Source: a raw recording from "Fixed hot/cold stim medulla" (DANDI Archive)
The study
The authors image live larval zebrafish while the water flowing past them is warmed and cooled, to ask how medulla neurons represent hot and cold.

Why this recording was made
It is one of many; optical planes were recorded one after another, each during its own run of the same temperature sequence. This is plane index 11 of fish 92 (5 days post fertilisation, nac -/-; Elavl3-H2B:GCaMP6s), aimed at the medulla; neighbouring regions may be included. The indicator sits in neuronal nuclei: each small spot is a nucleus, brighter when its neuron is active. One grey panel, 0.893 µm per pixel (about 400 µm wide), 171 frames, each a 6.3 s average (15 raw frames), 0-1068 s; faster changes are blurred. Smoothed, fixed contrast, gamma 0.75; no motion or bleaching correction. Speckle is photon noise; focus may drift; the view may be rotated or mirrored. Approximate temperature (°C): 24.5 to 28 s; 18.7 by 79 s; 24.6 by 104 s; 23.6 by 138 s; 30.1 by 164 s; 27.8 by 193 s; 32.7 by 221 s; near 31.8 to 309 s; 18.4 by 412 s, held to 499 s; 24.8 by 544 s, held to 627 s; 31.3 by 656 s, near 31.4 to 743 s; 25.5 by 804 s; 24.2 by 867 s; 18.4 by 924 s, held to 971 s; 28.2 by 1007 s; 24.6 by 1051 s; 28.9 at the end.

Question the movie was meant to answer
Does nuclear calcium signal in this plane change with water temperature, and if so, where and when?

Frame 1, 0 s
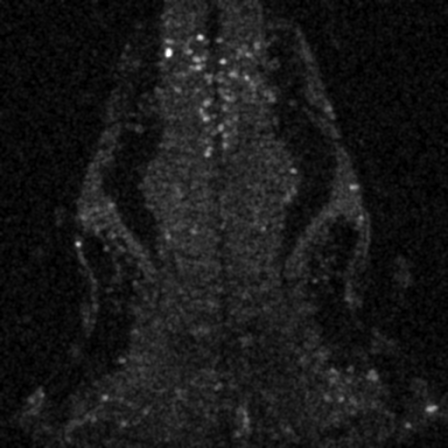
This is the hindbrain of a 5-day-old zebrafish larva, where medullary neurons receive sensory input and shape the commands that drive swimming. From other work in larvae, water temperature is sensed by sensory neurons, including those of the trigeminal ganglia, whose axons enter the hindbrain; downstream neurons can then signal warmth, cold, or a change in either. When a neuron fires, calcium enters the cell and spreads into the nucleus, where H2B-GCaMP6s brightens. This nuclear signal rises and decays over seconds, so it reports sustained activity better than single spikes. The coming cooling and warming will test which neurons follow temperature, and whether they respond to its level or its change.

At about 24.5 °C, before the first cooling, a limited set of neurons already has a high nuclear signal. They lie in loose paired columns beside the dark midline in the narrow part of the brain, probably the medulla. Most of the wider tissue is dim and diffuse, consistent with neuropil or quiet nuclei. The dark cavities with pale walls on both sides are probably the inner ears, and a few scattered bright cells lie farther out. One frame cannot separate tonic firing from strong indicator expression, so this is only the baseline.

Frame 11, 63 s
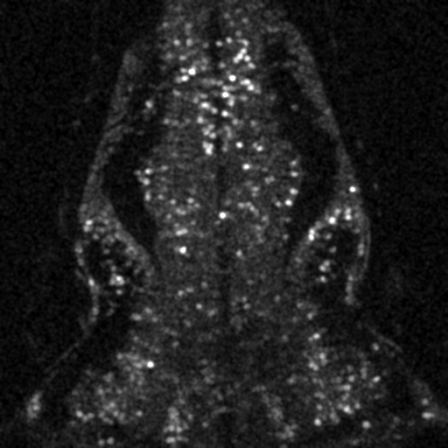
Cooling is accompanied by the progressive recruitment of neurons on both sides of the hindbrain, but some activity rises before it. Between 13 and 25 s, with the water still near 24.5 °C, neurons in the midline columns and in a cluster across the narrow medulla brighten, and by 19 to 25 s so do a few cells beside the presumed ears. These early gains cannot be cold responses unless the approximate temperature record lags; a focus shift probably contributes, since the pattern of nuclei changes from 0 to 13 s.

From 44 to 63 s, as the water falls toward about 20.5 °C, many more neurons join: along both lateral margins, across the wide central region that was nearly silent, and in the tissue at its broad end. Bright nuclei rise from about 100 at 25 s to over 220 at 63 s. Cells in the pockets beside the brain rise too; some may be cranial ganglion neurons.

The graded build-up suggests spreading or strengthening cold drive, perhaps with different thresholds, integrated by slow nuclear calcium. Cold could also slow calcium clearance or brighten GCaMP, but the patchy increase argues against a purely optical effect. Level and rate coding remain confounded while the temperature is still falling. The tissue also shifts along the body axis as the water cools, so some cells may be moving into view.

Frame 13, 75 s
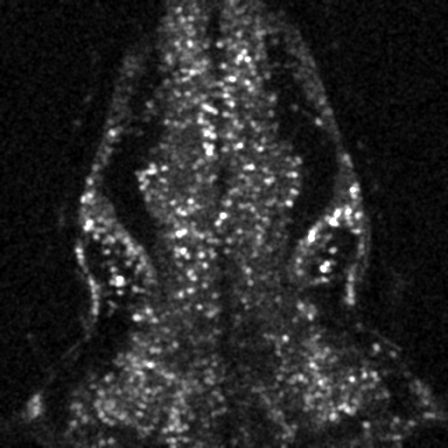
Cold-associated recruitment accelerates as the water approaches its 18.7 °C minimum. Between 63 and 75 s, from roughly 20.5 to 19 °C, many more neurons light up through the narrow medulla, which now carries dense bright nuclei well beyond its midline columns, and through the wider hindbrain and the flanks of the broad end. Between the pockets of bright cells, a group beside the midline builds over both steps, much more strongly on one side. Cells in and around those pockets also strengthen; if the pockets are cranial ganglia, sensory neurons may be among them, though this label cannot identify them.

The steeper growth in colder water fits a response that strengthens with cold level, but the water is still cooling, and accumulated nuclear calcium from earlier firing would look similar.

Not every neuron gains: several bright medullary nuclei fade, and an outlying cell nearly disappears. Some may be adapting or inhibited, but the head outline and its cells also change, so a focus shift probably contributes. Nuclei that stay in place, such as those along the lateral hindbrain margins, are safer evidence than newly appearing ones.

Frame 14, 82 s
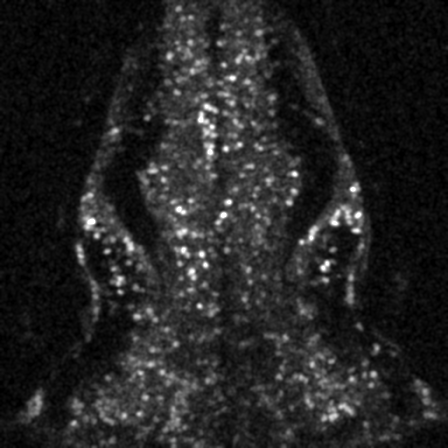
Part of the cold-associated activity is already subsiding as the water passes its minimum and starts to rewarm, while other neurons hold their signal. Between 75 and 82 s, the cluster at one lateral hindbrain margin fades, as do many scattered nuclei in the wide hindbrain and narrow medulla, and the broad end dims modestly. The one-sided midline column stays bright, with one nucleus at its narrow-end side strengthening. Several nuclei at the opposite margin and many cells around the presumed ganglia also persist.

The water is still near 19 °C, so the early fading fits neurons driven by cooling itself, or adapting ones, better than a pure cold-level code. Persistent nuclei could encode cold level or simply clear calcium slowly; further rewarming should help separate these.

Small changes in tissue outlines mean focus drift may contribute. The faded margin cluster also changes shape, so the earlier note was too confident in treating both margins as stable evidence.

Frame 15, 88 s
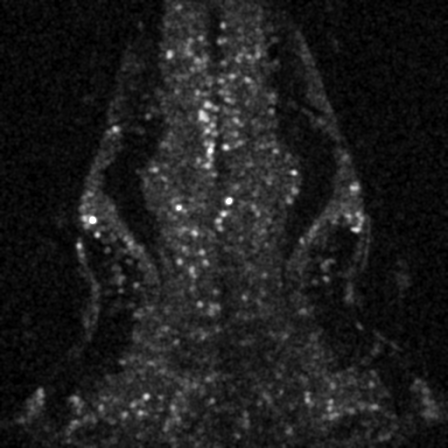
The cold-recruited population is now switching off as the water rewarms to roughly 21 °C. Between 82 and 88 s, nuclei dim through the wide hindbrain, the narrow medulla and the broad end, and in both pockets of presumed ganglion cells, where the row along one inner edge nearly disappears. These neurons were being recruited at about this temperature on the way down. Slow calcium clearance should leave them brighter on the way back, so their decline favours a response to cooling itself, or adaptation, over a pure cold-level code.

Other neurons outlast this decline. The one-sided midline column stays bright, as do a few nuclei at one hindbrain margin. A nucleus beside the midline and one next to a presumed ear strengthen; they may respond late to cold or begin responding to warming.

The changed tissue outline at the broad end suggests that focus drift exaggerates the loss there, but the selective survival of neurons elsewhere argues against drift alone.

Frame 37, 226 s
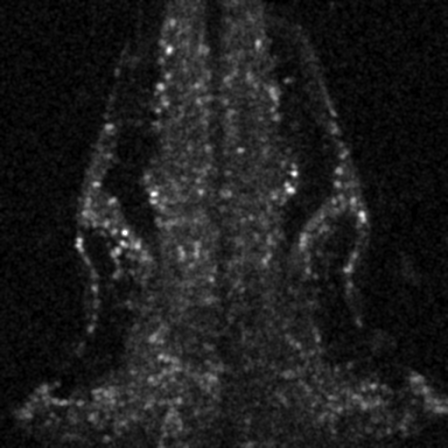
Most cold-recruited hindbrain neurons become quiet early, by 94 to 101 s, while the water is still only 22-24 °C, and even the one-sided midline column has largely faded by 113 s. The strong nucleus beside the midline also fades, weakening the suggestion that it was beginning to respond to warming.

A cluster across the narrow medulla then switches on at 113 s and peaks near 126 s, in water of about 24 °C; scattered wide hindbrain neurons join at 132 s. Many of the same nuclei were active at 13-63 s, so they did not need a preceding deep cold. They subside by 151 s during warming and return weakly around 188-201 s, after the water dips to 27.8 °C. Activity in mild water, suppressed by warming, would fit, as would sensitivity to slight cooling.

Near 31 °C, at 214 s, many neurons brighten within one averaged frame: along the medulla's lateral edges, at both wide hindbrain margins, beside the midline between the presumed ganglia, and in one ganglion pocket. Some fade by 220-226 s, while the margin groups persist. Heat-driven neurons may be included, perhaps with a brief arousal or swim response. However, tissue outlines and the nuclear pattern also change more at this step than at any other, so a movement to a new depth probably brought many of these cells into view.

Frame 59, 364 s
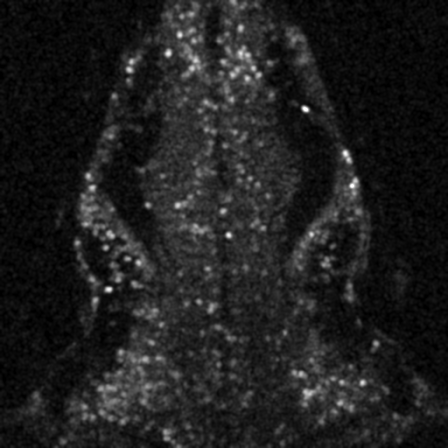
Cooling recruits hindbrain neurons again, this time from a hot starting point. Through the hot hold, most of the brain stays quiet, while paired groups at the wide hindbrain's lateral margins keep signalling from 226 to 295 s. They weaken by 320 s as cooling begins and are largely lost by 364 s. Their persistence makes sustained warmth drive more plausible than the 226 s note allowed, though focus shifts still blur the evidence.

By 339 s, with water probably near 28 °C, clusters on both sides of the narrow medulla switch on. By 364 s, activity extends along the midline columns and strengthens in the presumed ganglia and the flanks of the broad end. The water is then only about 24-25 °C, near its starting value, when most of these regions were quieter. That argues strongly for sensitivity to cooling itself, or to temperature relative to recent warmth, rather than absolute cold. Declining warm-driven inhibition could contribute. Tissue outlines shift by 364 s, so individual cells cannot all be matched.

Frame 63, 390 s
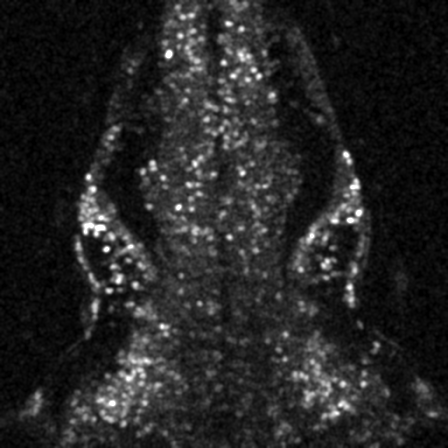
Deeper cooling keeps adding neurons to the cold-associated response as the water falls from roughly 24-25 °C toward 21 °C. The narrow medulla fills with bright nuclei, and recruitment spreads along the midline columns into the wide hindbrain. A cluster at one lateral hindbrain margin builds mainly from 377 to 390 s; these cells may differ from the warm-associated margin cells.

Recruitment is staggered. In one presumed ganglion, a tight group brightens sharply by 377 s, while several cells in its counterpart strengthen mostly at 383-390 s. Both flanks of the broad end rise steadily, but its centre stays dim. If cooling is roughly steady, this growth suggests different cold thresholds or slow integration, rather than a simple readout of cooling rate.

A bright cell beside one presumed ear disappears by 377 s, and outer tissue near the narrow end fades, probably partly through focus drift. Many ganglion cells strengthen in place, so drift alone is unlikely.

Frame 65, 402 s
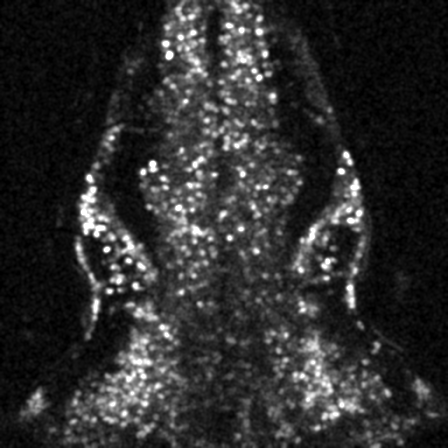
Cold-associated recruitment accelerates as the water passes roughly 20.5 °C. Neurons are already joining from 390 to 396 s, in the medulla, the wide hindbrain and the broad-end flanks, and the step to 402 s is about twice as large. The narrow medulla fills out toward its lateral edges, and nuclei appear along the wide hindbrain margin that had been dim. Toward the broad end, the wide hindbrain gains more active neurons on one side of the midline, while both flanks of the broad end become densely bright and its centre stays weak.

The presumed ganglia do not lead as a whole. Cells inside the pockets keep strengthening alongside the hindbrain, but cells in the tissue between ear and pocket were well advanced by 377-390 s. If cold sensors are among these earlier cells, the hindbrain may be amplifying or integrating input that is already high.

The same steepening between about 20.5 and 19 °C occurred during the first cooling, from a different starting temperature. That favours a shared nonlinearity in cold level, though arousal or a swim bout could also recruit many neurons together. The medullary midline gap sharpens and fine tissue strands appear, so a small focus shift may add some nuclei, but cells that brighten in place support real recruitment.

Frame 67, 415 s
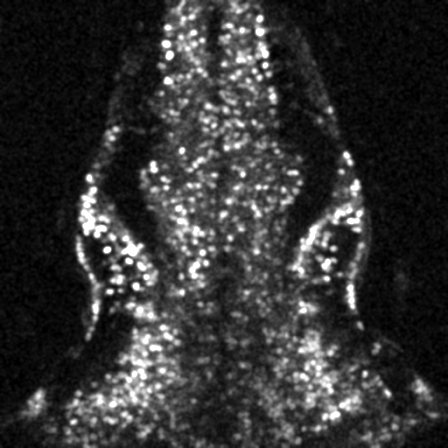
The hindbrain's cold-associated response is still building as cooling ends near 18.4 °C and the hold begins. Between the presumed ganglia, a compact group on one side of the midline brightens at 408 s and again at 415 s. The opposite side rises over the same steps, but only about half as much, so the difference is one of strength, and a tilted plane could produce it. A group in a similar place built near the first cold minimum with much the same time course as the neurons around it. If it is the same group, it is a candidate for signalling deep cold, or for integrating cold input.

Nuclei along the medulla's lateral edges and one wide hindbrain margin also strengthen, as do cells in the pockets and along their inner edges, so sensory input may not have peaked by 402 s. Meanwhile, two bright nuclei near the midline fade and one at the opposite margin dims, perhaps through adaptation or inhibition. Fine tissue strands change too, so a slight focus shift may contribute.

The hold can now separate cold level from cooling: rate-driven neurons should fade, while level-driven ones should persist.

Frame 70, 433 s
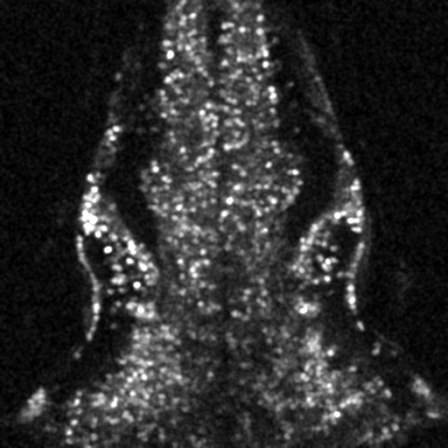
With the water held near 18.4 °C, many cold-recruited neurons are now losing activity although the cold persists. The signal stays near its peak until 427 s, then dims by 433 s through the narrow medulla, the one-sided midline column and both flanks of the broad end. Since temperature is nearly steady, this decline supports neurons driven by cooling itself, or adapting to cold, with slow nuclear calcium clearance stretching their decay.

The presumed ganglia decline too. Many nuclei inside them remain bright, but one pocket has lost about a quarter of its cold response by 433 s, much like the wide hindbrain, and the row along one inner edge weakens. If cold sensors are among these cells, sensory adaptation could by itself explain part of the hindbrain's decline. Cells in the tissue beside the ears keep more of their signal. The compact one-sided group also fades, though it still stands out, so it may only partly track cold level. A few nuclei beside the midline, including a small group on the opposite side, strengthen and may respond late.

The tissue barely moves over these frames and most nuclei keep their pattern, so lateral drift explains little of the loss; a small change in depth cannot be excluded.

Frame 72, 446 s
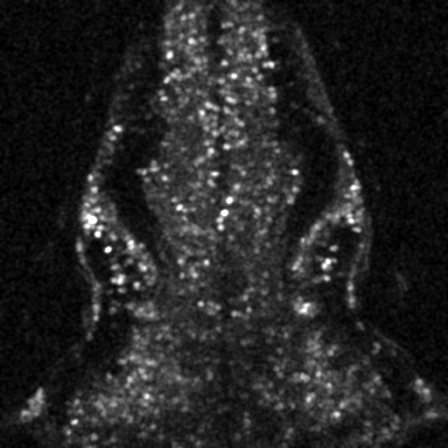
The hindbrain keeps adapting to sustained cold: from 433 to 446 s most cold-recruited neurons lose signal in two steps, although the water stays near 18.4 °C. The loss is strongest in the wide hindbrain and both flanks of the broad end, while the narrow medulla keeps more active nuclei. The compact one-sided group shrinks to a few moderately bright nuclei, weakening its case as a signal of cold level.

A minority behaves differently. In the wide hindbrain, a short chain of nuclei beside the midline brightens at 440 s and again at 446 s, making these neurons candidates for late or integrating responses to cold, though swim-related activity is possible. Several cells within the presumed ganglia also stay bright while their inner edges dim, so some sensory drive may persist as downstream neurons adapt.

The head's outer edge dims too, so a focus shift probably exaggerates the loss, but it cannot easily explain opposite changes among neighbouring nuclei.

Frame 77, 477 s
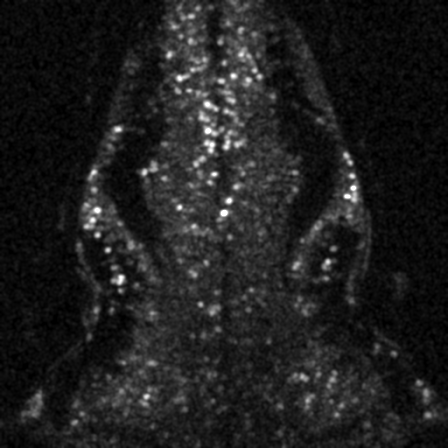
Under constant cold near 18.4 °C, hindbrain activity is narrowing from a widespread response to a smaller persistent population. From 446 to 477 s, the broad end's flanks, the lateral wide hindbrain and the compact one-sided group keep dimming gradually, as expected if their neurons respond to cooling or adapt to cold.

In contrast, paired columns beside the midline, where the medulla meets the wide hindbrain, stay bright, and several of their nuclei strengthen by 465-477 s. About a minute into the hold, slow calcium clearance alone cannot explain a rise, so these neurons are better candidates for cold level or for integrating sustained input. The late-rising chain splits: two nuclei remain bright while its members nearer the broad end fade by 471-477 s, so not all of them integrate cold.

Some ganglion cells persist, but many neighbours and the inner edges dim, so sensory adaptation may contribute alongside downstream adaptation. Changes at the medulla's lateral edges suggest slow focus drift exaggerates some losses.

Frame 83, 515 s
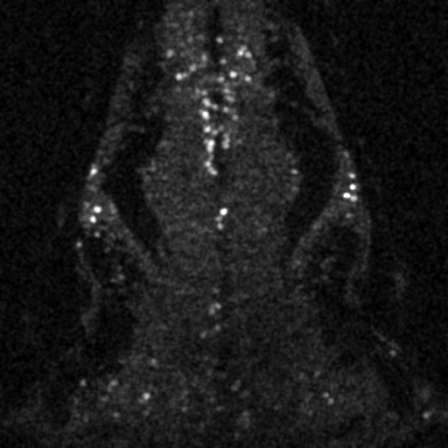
Rewarming rapidly silences neurons that had kept signalling through the cold hold. From 477 to 496 s, near 18.4 °C, the active population changes little, so adaptation had largely levelled off and many remaining neurons were probably carrying a tonic cold signal. From 503 to 515 s, as water rises to roughly 20-21 °C, nuclei fade across the lateral medulla, the wide hindbrain and the broad end's flanks. Many ganglion-pocket cells fade too, so reduced sensory drive may contribute. Similar temperatures recruited neurons during cooling, so warming probably also suppresses activity, or the response depends on recent temperature.

The paired midline columns, a nucleus of the late-rising chain and a few outer cells outlast this loss. A short extension of one column even strengthens around 496 s and persists, suggesting slow integration. Persistence in warmer water would weaken the 477 s proposal that the columns encode cold level. Surviving nuclei mostly keep their positions, so focus drift alone cannot explain the shutdown, though changes in outer tissue suggest some contribution.

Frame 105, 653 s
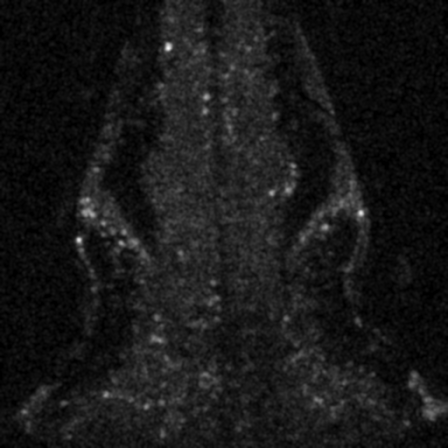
Rewarming to neutral temperature ends the remaining cold activity, and another medullary population takes over. By 540 s, near 24 °C, the midline columns have largely faded, along with most bright cells in the presumed ganglia. This favours tonic cold drive for the columns over the long-lasting integration suggested at 515 s, although the outlines also shift.

A cluster across the narrow medulla switches on by about 540 s, is strongest around 553-565 s, and continues at roughly half strength to 628 s. Its arrangement matches nuclei that were active at 13-63 s and again near 126 s. Because they were active before any deep cold, rebound from cold is not needed; these neurons probably fire in mild water, with some decline as they adapt.

Heating then silences them: the cluster weakens by 641 s, near 28 °C, and has almost vanished by 653 s, near 31 °C, perhaps through warm-driven inhibition. A short row brightens at one lateral hindbrain margin from 647 s, resembling the earlier warm-associated group, and cells inside and along one presumed ganglion begin to rise, so warm-sensitive sensory neurons may be included. Ear and outer-tissue outlines change markedly by 653 s, so a focus shift probably explains part of this exchange; the coming hot hold can test whether the margin response persists.

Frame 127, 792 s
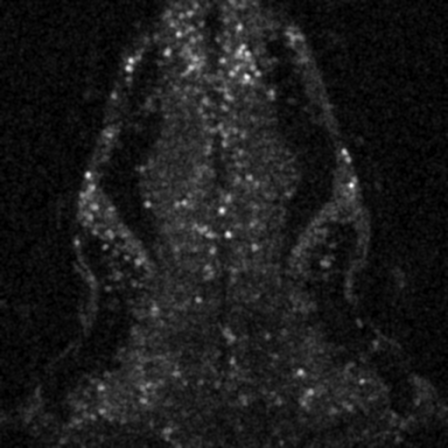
Warm drive gives way to cooling drive in the hindbrain, as it did after the first hot hold. Near 31.4 °C, the row at one lateral margin keeps signalling from 653 to 722 s, with a weaker group appearing opposite by 722 s. It fades by 748 s, just as cooling starts, and is nearly gone by 766 s. This repeat strengthens the case that these neurons report sustained warmth.

Clusters on both sides of the narrow medulla strengthen by 766 s and are dense by 792 s, while activity spreads down the midline columns. The water is then still about 27 °C, above its starting value, so cooling itself, or release from warm-driven inhibition, explains this better than absolute cold. Cells in one presumed ganglion dim around 766 s and brighten again by 792 s, perhaps because warm- and cooling-sensitive cells take turns.

Some medullary and outer cells appeared by 722-748 s, before substantial cooling and alongside changing outlines, so focus drift probably contributes.

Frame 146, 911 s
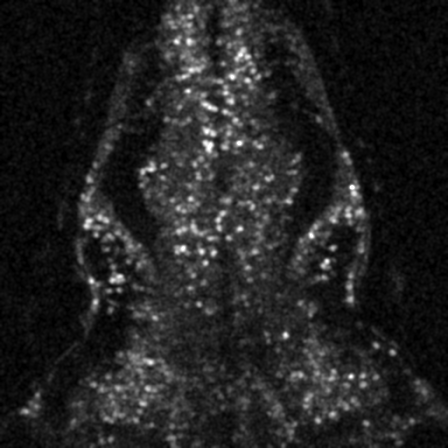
A pause in cooling lets much of the hindbrain fall quiet, and further cooling then recruits it again. As the water slows from about 26.7 °C toward 24-25 °C, nuclei fade in the lateral medullary clusters, the wide hindbrain and the broad end's flanks, reaching a low by 829-854 s. Similar temperatures during the second, continuous cooling came with stronger activity, so cooling rate and recent history clearly matter.

Paired midline columns stay active through this lull, then strengthen from 873 s. Their activity in mild water corrects the purely tonic cold interpretation at 653 s; slight ongoing cooling or recent warmth may sustain them. The cluster across the narrow medulla that was active in earlier mild periods also returns, from about 854 s. This time the water comes from the hot side, which further weakens rebound after cold as its cause.

By 892 s, near 22 °C, presumed ganglion cells, broad-end flanks and wide hindbrain are all rising modestly. Recruitment steepens at 911 s, near 20 °C, in the wide hindbrain and at one of its margins, with the other margin lagging. Steepening at similar temperatures in both earlier coolings makes a cold-dependent threshold likelier than a chance swim bout, although temperature-locked swimming remains possible. Outline changes suggest focus drift adds some nuclei.

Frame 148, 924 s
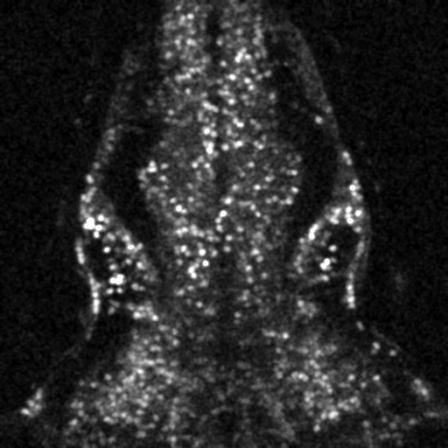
The response to this cooling is nearing its peak as the water reaches 18.4 °C. After the rise at 911 s, recruitment takes another large step by 917 s and a smaller one by 924 s. Nuclei fill the medulla out to its lateral edges, and both flanks of the broad end become denser and extend toward the presumed ganglia. Yet the overall rise is only a little over half of that at 415 s, and close to that of the first cooling, although all three ended near the same temperature. The second cooling started from about 32 °C and lasted longer, so the size of the drop, its duration or recent warmth helps set the response.

Cells within the ganglia and along their inner edges brighten too, so rising sensory drive may contribute if cold sensors are among them. Between the ganglia, a compact group on one side of the midline strengthens in step with its neighbours, with its brightest pair appearing by 924 s; the opposite side responds more weakly. It joined both earlier deep coolings as well, and its fading in the last hold argues against a steady cold-level signal.

Some nearby nuclei and a midline medullary nucleus dim meanwhile, so the gain is not uniform. The head's outer edges beside the ganglia also brighten, so focus drift or a direct cold effect on the indicator may add to the rise.

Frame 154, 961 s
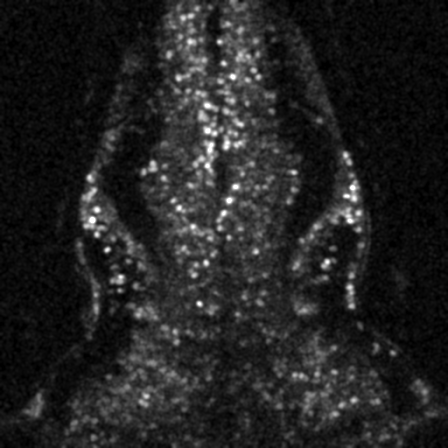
Holding the water near 18.4 °C again separates neurons that adapt from others that stay active. From 924 to 961 s, nuclei fade across both flanks of the broad end and at the wide hindbrain's lateral margins, which lose roughly half or more of their response. The medulla and the central wide hindbrain adapt less, keeping about two-thirds, with a brief rise around 955 s. The compact one-sided group shrinks to a few nuclei. Tissue outlines barely move, so this repeat of the second cold hold supports adaptation, or drive by cooling itself, more firmly than before. Adaptation is gentler this time, perhaps because the preceding cooling was smaller. A direct cold effect on the indicator should not fade at constant temperature, so it cannot explain most of the peak.

Paired midline columns, where the medulla meets the wide hindbrain, stay bright, and several of their nuclei strengthen by 949-961 s. A chain beside the midline also persists, as in the last hold. These neurons probably integrate sustained cold or signal its level, even if recent history also affects the columns.

The presumed ganglia's inner edges dim while some cells inside them remain bright, so sensory drive may be only partly adapting.

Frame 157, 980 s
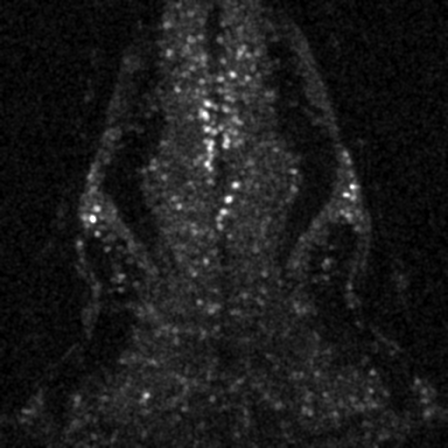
Rewarming switches off most of the cold-sustained activity within about 10 s, repeating the shutdown after the second cold hold. From 961 to 967 s, with the water still near 18.4 °C, the active population changes little. Nuclei then dim by 974 s and much more by 980 s, when the water has warmed only to roughly 19-20 °C, across the lateral medulla, the wide hindbrain and the broad end's flanks. The water is still cold enough to have recruited these neurons on the way down, and a rise of only 1-2 °C suffices, so warming probably withdraws their drive or actively inhibits them.

Many presumed ganglion cells and their inner edges fade over the same steps, so falling sensory input may contribute, though a few bright cells remain. The midline columns, one side more than the other, and most of the chain beside the midline outlast the loss. They may integrate cold input or simply clear calcium slowly. Survivors keep their positions and tissue outlines are fairly stable, so focus drift explains little here.

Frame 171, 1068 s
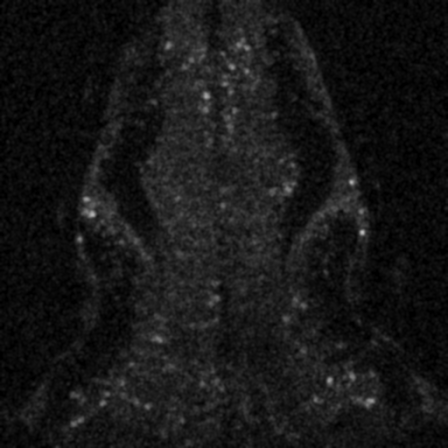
Rewarming ends the remaining cold activity, leaving the mild-temperature medullary population active. By 993 s, the midline columns are mostly quiet and the chain beside the midline has nearly vanished, while a few bright cells beside the presumed ganglia last until about 999 s. The brief survival of columns and chain at 980 s therefore probably reflected slow calcium clearance or waning cold drive rather than long integration.

From 1005 s, as warming levels off near 28 °C, clusters brighten on both sides of the narrow medulla, strengthen as the water cools, and peak around 1030-1043 s. Their arrangement matches the nuclei active at 13-63, 113-138, 540-628 and 854-892 s. Since those periods followed steady mild water and heat as well as cold, rebound is not required. They began near 28 °C here yet fade by 1062 s in water no warmer, as warming resumes, so the direction of change matters more than the absolute temperature. This again suggests warm-driven suppression.

A nucleus at one lateral margin, bright from 1011 to 1055 s, is lost by 1068 s as a small group strengthens opposite. The latter may be warm-driven, but changing ear and head outlines suggest that focus shifts contribute to these exchanges.

